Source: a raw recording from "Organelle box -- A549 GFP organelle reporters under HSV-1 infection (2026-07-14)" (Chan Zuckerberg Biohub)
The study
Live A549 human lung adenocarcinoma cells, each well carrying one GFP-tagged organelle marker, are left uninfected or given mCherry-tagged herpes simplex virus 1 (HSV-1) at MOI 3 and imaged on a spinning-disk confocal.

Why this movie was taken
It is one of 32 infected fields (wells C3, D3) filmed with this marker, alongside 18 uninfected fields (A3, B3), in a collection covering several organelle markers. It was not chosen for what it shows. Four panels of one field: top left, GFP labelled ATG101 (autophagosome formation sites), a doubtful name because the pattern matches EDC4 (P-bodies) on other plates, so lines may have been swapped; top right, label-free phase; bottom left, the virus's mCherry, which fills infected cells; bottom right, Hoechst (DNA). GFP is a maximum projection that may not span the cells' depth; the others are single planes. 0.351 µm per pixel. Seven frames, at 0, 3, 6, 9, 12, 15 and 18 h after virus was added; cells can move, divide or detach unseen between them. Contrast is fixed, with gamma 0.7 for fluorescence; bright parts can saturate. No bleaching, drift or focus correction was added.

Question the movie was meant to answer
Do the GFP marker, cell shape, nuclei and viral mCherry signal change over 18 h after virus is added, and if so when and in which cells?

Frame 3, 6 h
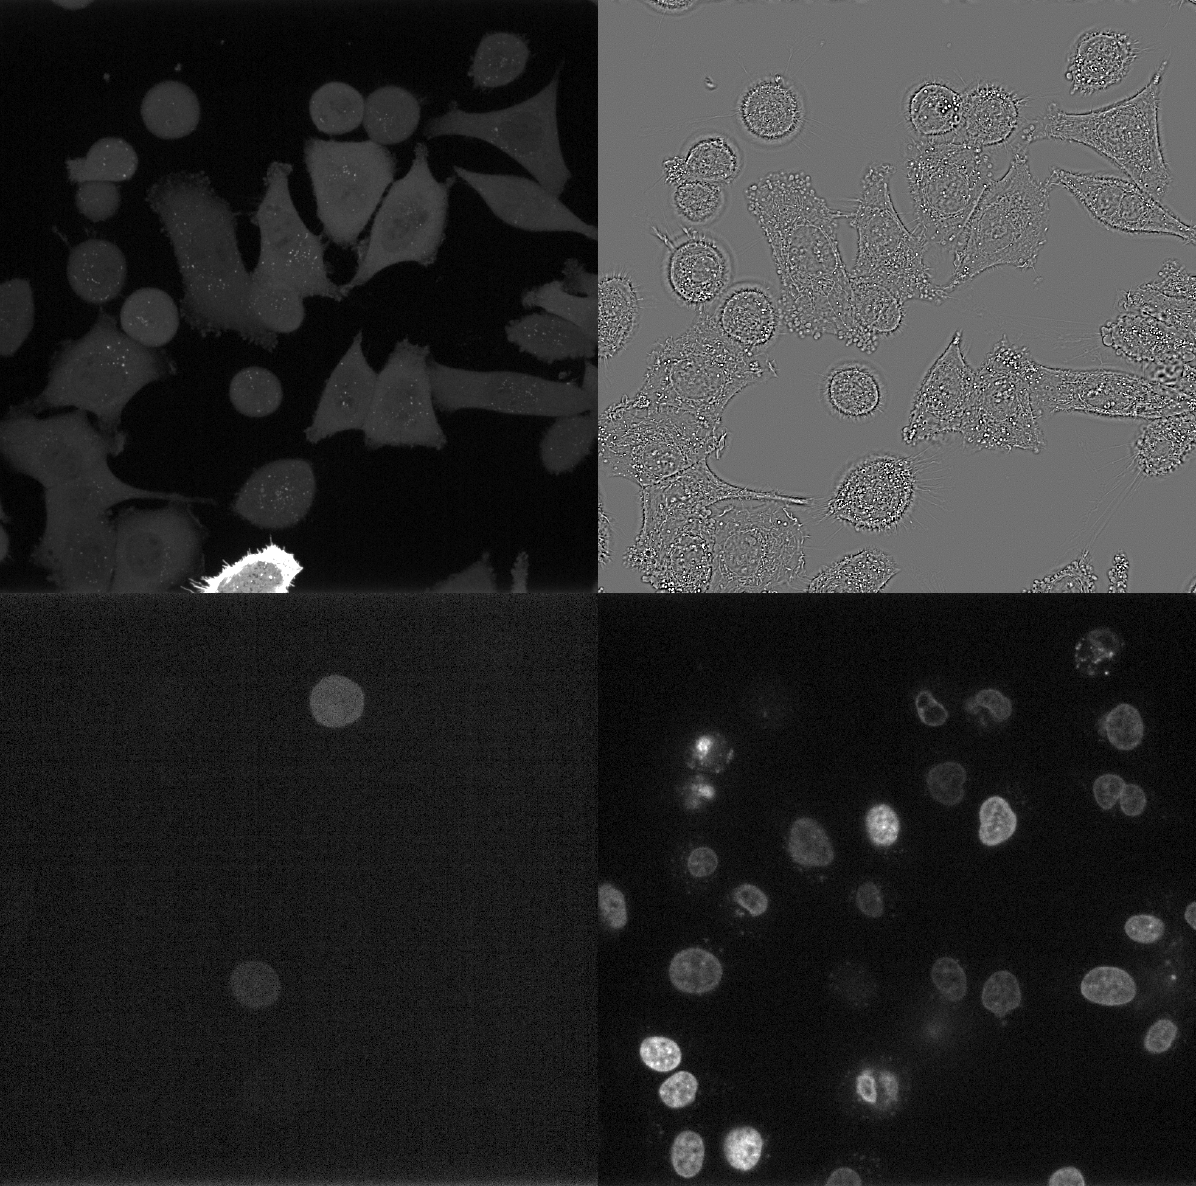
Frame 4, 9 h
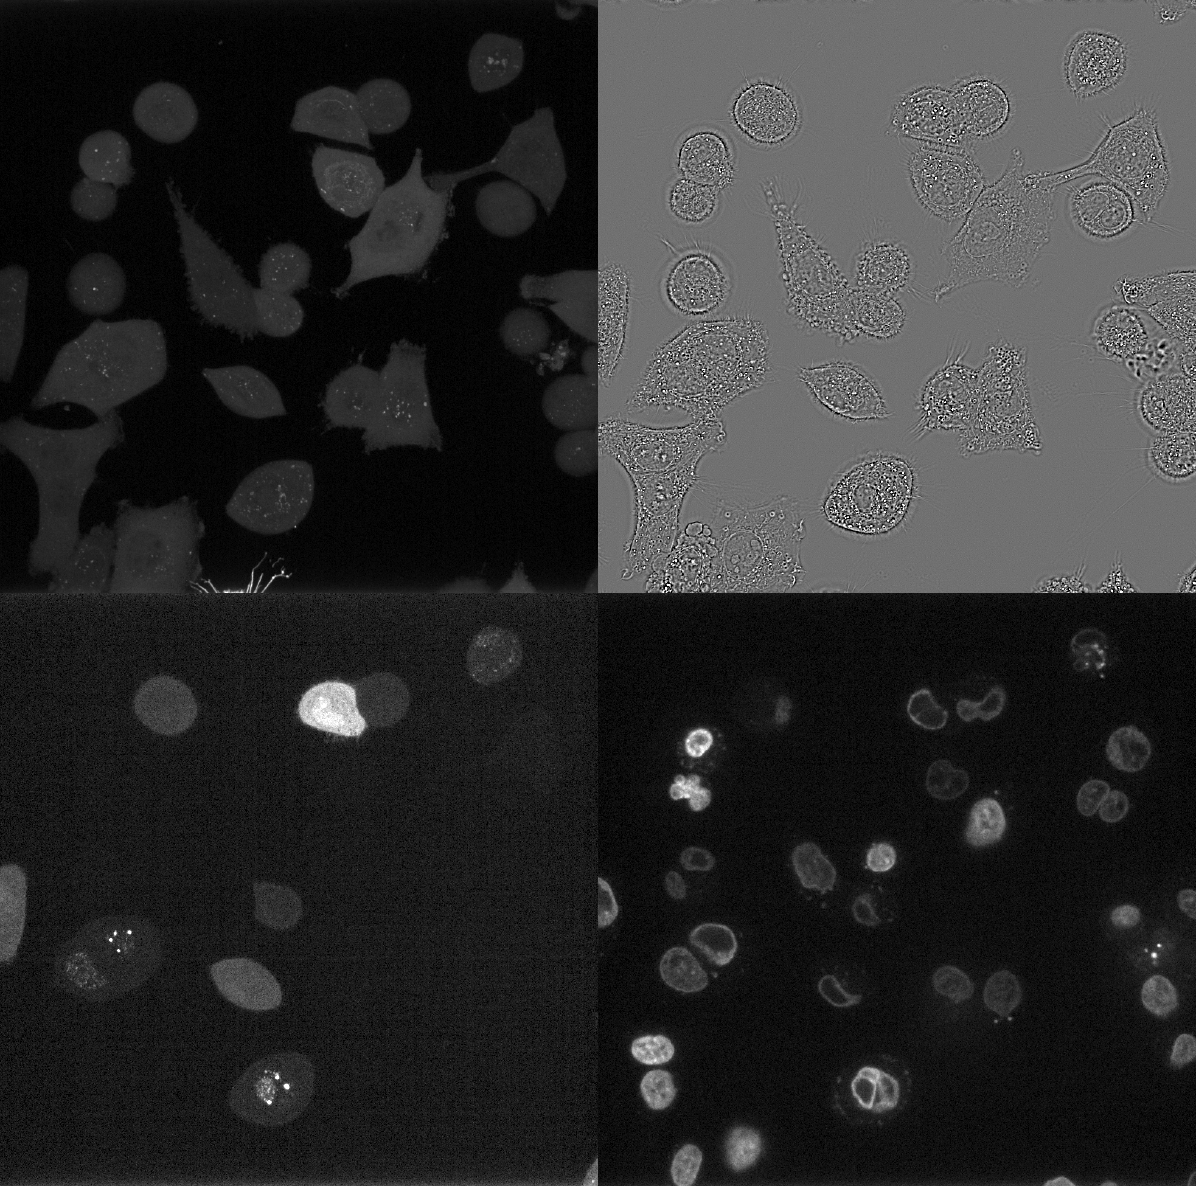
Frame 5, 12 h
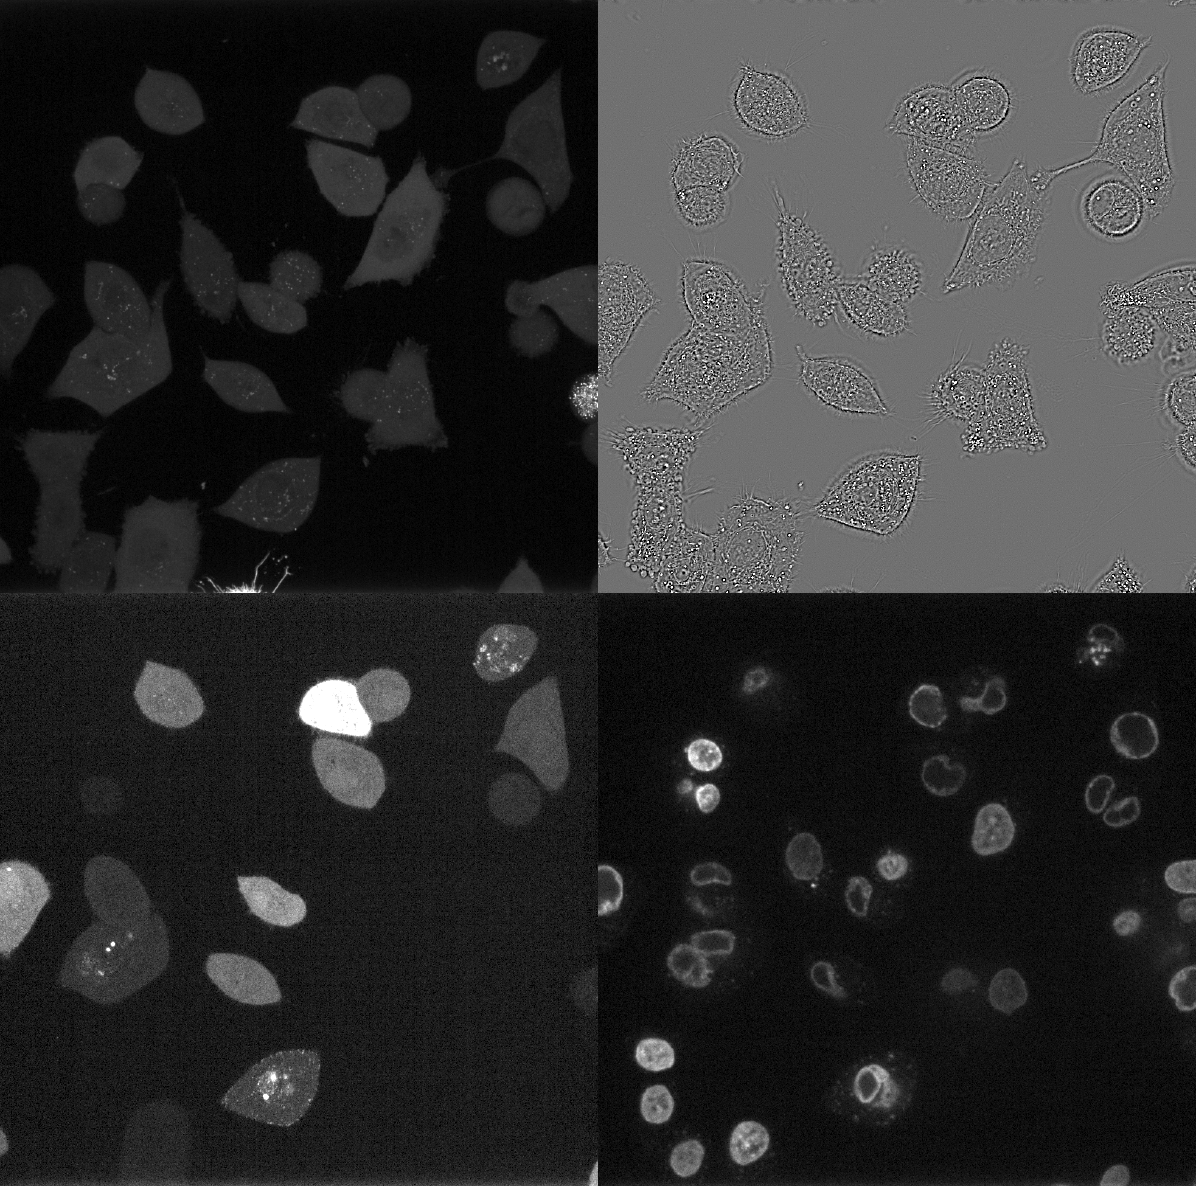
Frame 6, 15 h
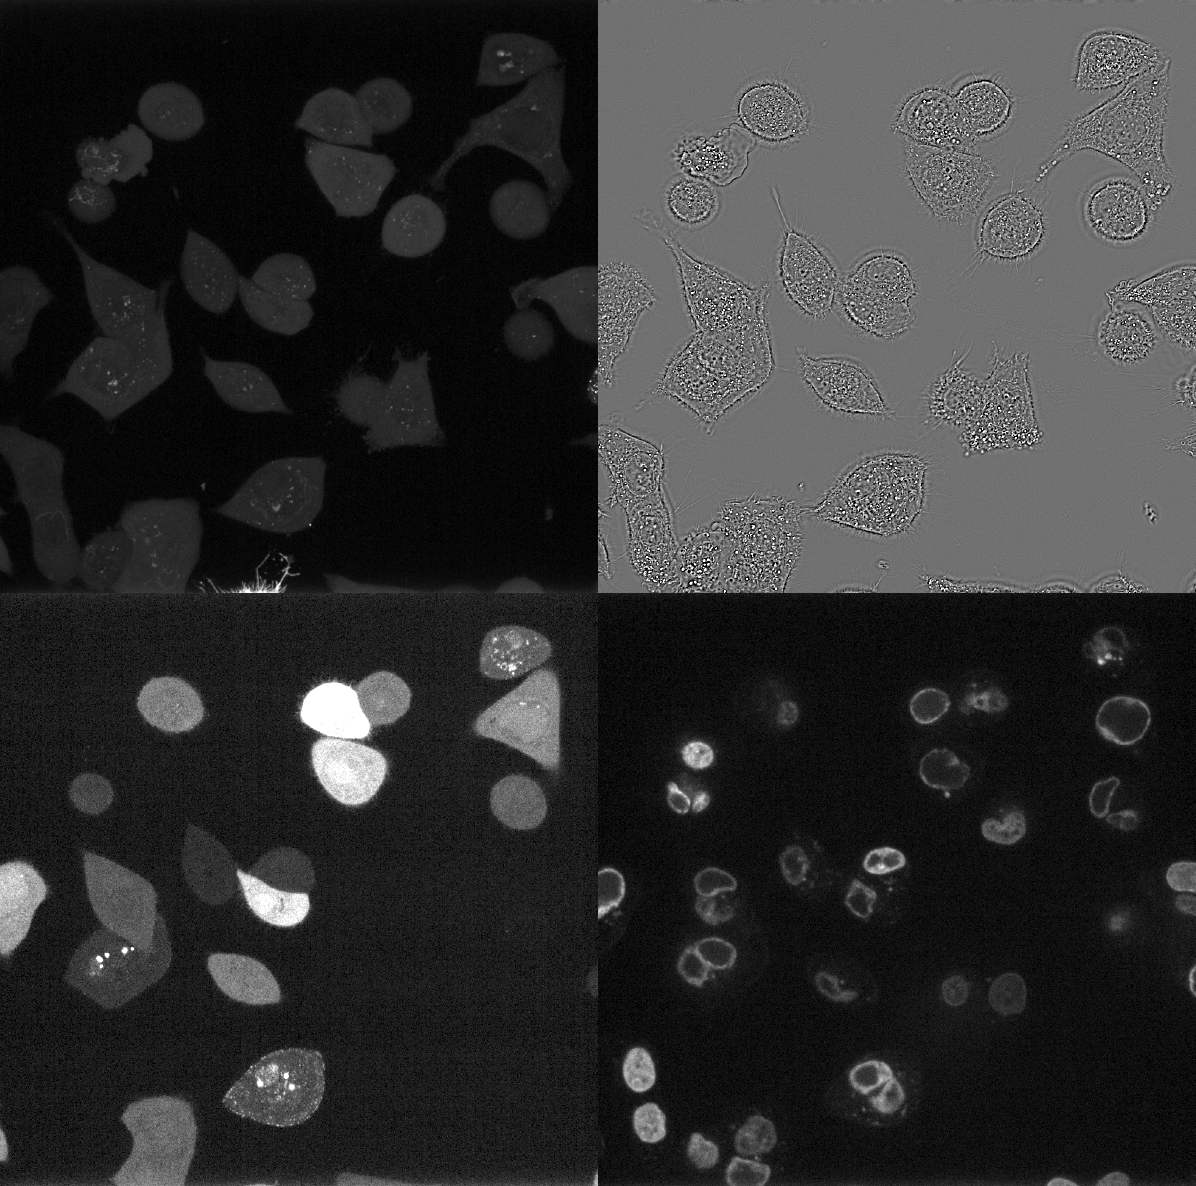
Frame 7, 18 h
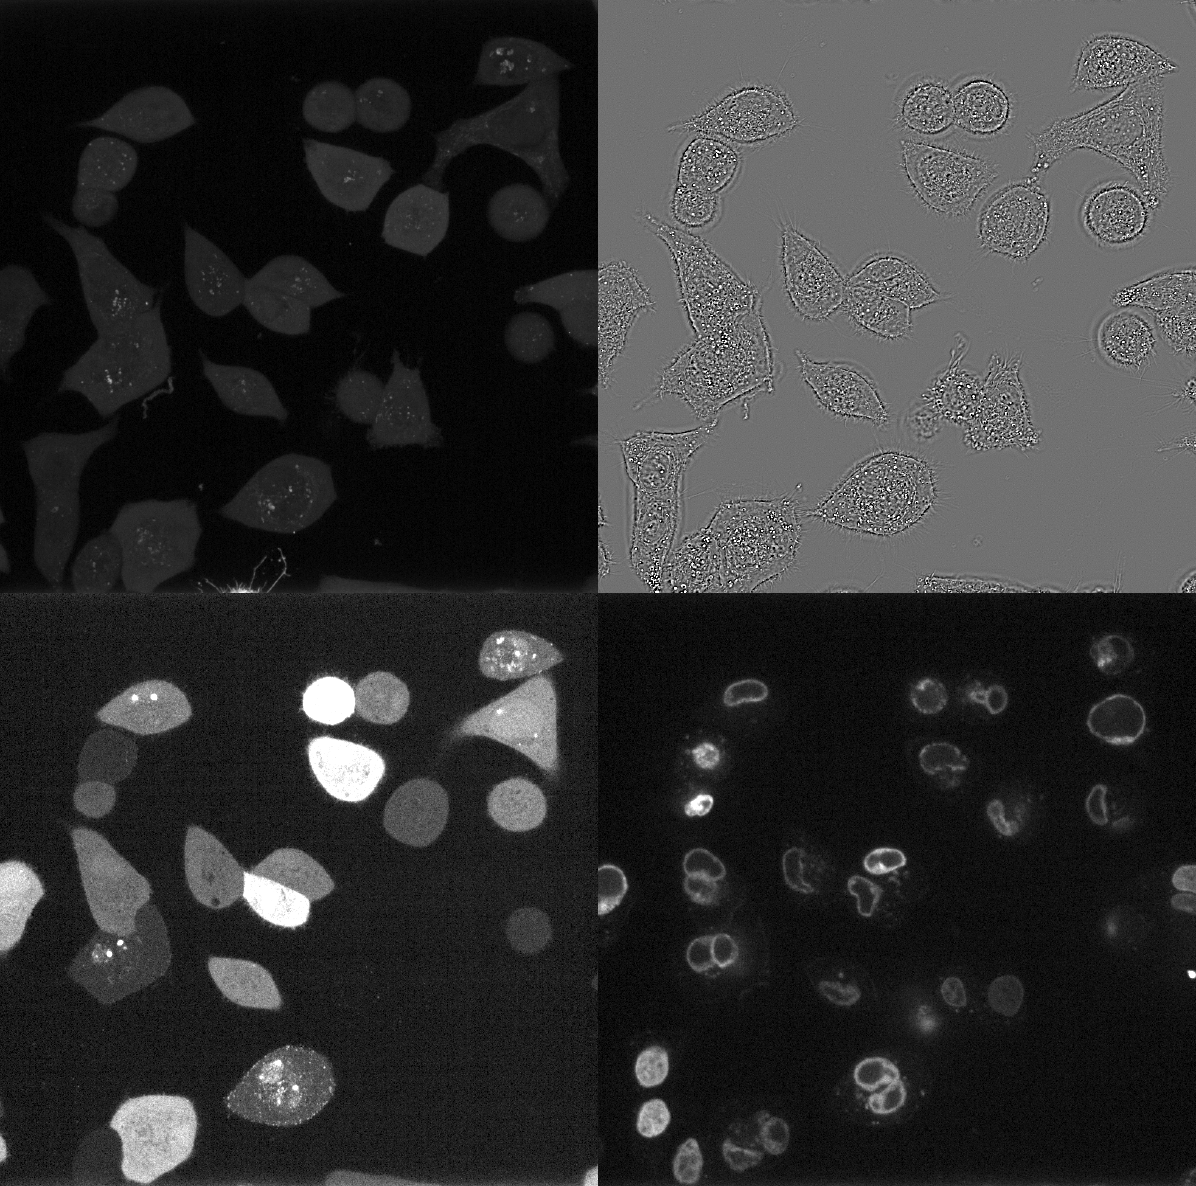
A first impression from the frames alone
Focus-rich, dim-cytoplasm mCherry cells versus brightly filled cells. Seen: three cells carry bright mCherry foci by 9 h, while their diffuse signal stays modest through 18 h. Other cells become bright almost uniformly. The upper-left cell fills first and gains two intranuclear foci only at 18 h. If the reporter were simply soluble, foci should not concentrate in relatively dim cells. Inference: mCherry may be fused to, or partition with, a viral structure, may aggregate, or the stock may contain reporter variants. Foci may also be hidden in saturated cells.

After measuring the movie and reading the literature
Red virus label's spots do not track dimness
In the last frames of four infected fields, the red viral label formed bright spots in 17 of 69 virus-altered nuclear regions and stayed smooth in 52, but the spotted ones were no dimmer than the smooth ones, and why some form spots is untested.

What went against the reading comes first: the spotted cells are not the dim ones. In the last frames of four infected fields, 17 of 69 Hoechst-dark, rim-enclosed nuclear regions in the focal plane held mCherry foci, at a local diffuse level of 0.19 against 0.20 in the 52 without (p=0.86). Whole-cell counts in the main movie agree. One other field leans dim (p=0.045, uncorrected) and one leans bright.

The foci themselves are real. All three named cells carry them at 9 h and keep them to 18 h. They recur in all three other infected movies opened (11 of 56 regions) and none was found in the one uninfected movie opened. In the main movie they do not follow GFP or Hoechst on average, though some foci in other fields do.

Two details fail. The central cell fills first, not the upper-left one (0.135 against 0.005 at 6 h). The upper-left cell's foci appear when its nucleus enters the plane (Hoechst sharpness 9.3 at 15 h, 18.9 at 18 h), so a late gain is not shown.

What remains is an even-handed split: at equal diffuse signal, some virus-altered nuclear regions have foci and most do not. The smooth ones are not merely insensitive, because injected foci were recovered in 50 of 50. The brightest cells are not scorable: recovery falls to 0.03 above 0.75 of full scale. mCherry is one plane, so foci above or below it may be missed, and 69 regions are fewer than 69 cells.

Why is untested. Herpes simplex builds capsids in the nucleus, and VP26 capsid fusions are known to give grains, aggregates and cytoplasmic dots (PMC3432071). The followed cells resemble that: nuclear speckle, large foci, and in the lower cell cytoplasmic and edge puncta. That is my preferred account at about 0.4. Against it, most of the regions counted are smooth late in infection, whereas that paper finds nuclear capsids in almost 90% of nuclei by 8 h. Two reporter forms in the stock (about 0.3), trapped or aggregated mCherry, or another viral partner remain open. Only the construct, capsid staining, z-stacks and plaque isolates could decide.

The reader's broader inference, that an evenly soluble reporter is not the whole story, is supported by the foci; its stated reason, that foci concentrate in dim cells, is not. The practical message is narrow: in these four fields, diffuse mCherry level does not predict foci, so brightness alone is an incomplete measure of infection.

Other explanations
1. Two reporter forms (fusion plus free mCherry, from a mixed stock, recombination or cleavage), about 0.3. For: 52 of 69 smooth against 17 with foci at matched diffuse level. Against: intermediates with foci and bright diffuse signal (6 of 20 regions at diffuse >=0.5), though co-infection would also give these. Untested: plaque isolates.
2. Soluble mCherry aggregating or trapped in autophagosomes or lysosomes, about 0.15. For: the upper-right cell has GFP clumps and Hoechst debris; some foci elsewhere have GFP or Hoechst excess. Against: foci lie inside nuclei in many cells and at low diffuse level.
3. Another viral partner or nuclear body (replication compartment, tegument, glycoprotein), about 0.15. For: evenly enriched nuclei in some bright field_D_3_7 cells. Untested: markers.
4. Imaging limits as a contributor (shown, not exclusive): single plane explains the upper-left cell's timing; saturation hides foci in the brightest cells.
5. Noise or hot pixels: rejected. Bleed-through: not seen in the main movie, not excluded for every focus elsewhere.

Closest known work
NEAREST, opened: PMC3432071 (Nagel 2012; passages). Same: tagged VP26 gives single, grainy and aggregate nuclei plus cytoplasmic capsids; cells differ at one time (GFP-VP26 aggregates in 25% of nuclei at 6 h, 70% by 10 h; mRFP fewer). Differs: known construct, Vero, HeLa, RPE and neuronal cells, fixed time points. Left as new: only that foci presence is unrelated to local diffuse mCherry in 69 regions of A549 cells with an unnamed reporter, a dataset caveat.
PMC5977239 (passages opened): tagged-VP26 viruses aggregate; some stocks reverted to non-fluorescent virus, not to free mCherry.
PMC4664988 (passages opened): review; VP26 is the commonest capsid tag.
PMC7948757 (passages opened): HSV-1 reporters, MOI 3 in one experiment, with infection stages co-existing at one time; different reporters and cells.
PMC3116869 (abstract only): in PRV, VP26-mRFP collects in nuclei while dTomato fills cells.
PMC6570482 (abstract only): HSV-1 single-cell heterogeneity.

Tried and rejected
Tests that failed or went against a reading:
- Fixed foci cut-off: noise-sensitive in bright cells; foci cells were brighter in three frames of the D3 fields (p=0.0015-0.023 without saturated cells), against the reader's rule.
- Marginated-nucleus filter: missed the known lower and left cells (failed its positive control); foci nuclei had higher local diffuse, p=4e-05 pooled, but focus light leaked into that value. Not used as proof.
- First enclosed-zone test: found the lower and left cells' zones at 9-18 h (foci in 15 of 15), but its saturated-pixel exclusion dropped zones whose foci saturate (main 18 h 1 of 8). Replaced by a diffuse <0.5 limit (6 of 13).
- Whole-cell spot rule: noise-scaled, misses foci in speckled nuclei.
- Two scripts failed or returned nothing and were rerun.
Could the display data have made it? mCherry is one plane, not a projection or average, so foci are not made by projecting; absence of foci can be. Gamma was undone assuming black at grey 0; saturation clips peaks; three-hour gaps mean the order speckle to foci is inferred between frames.

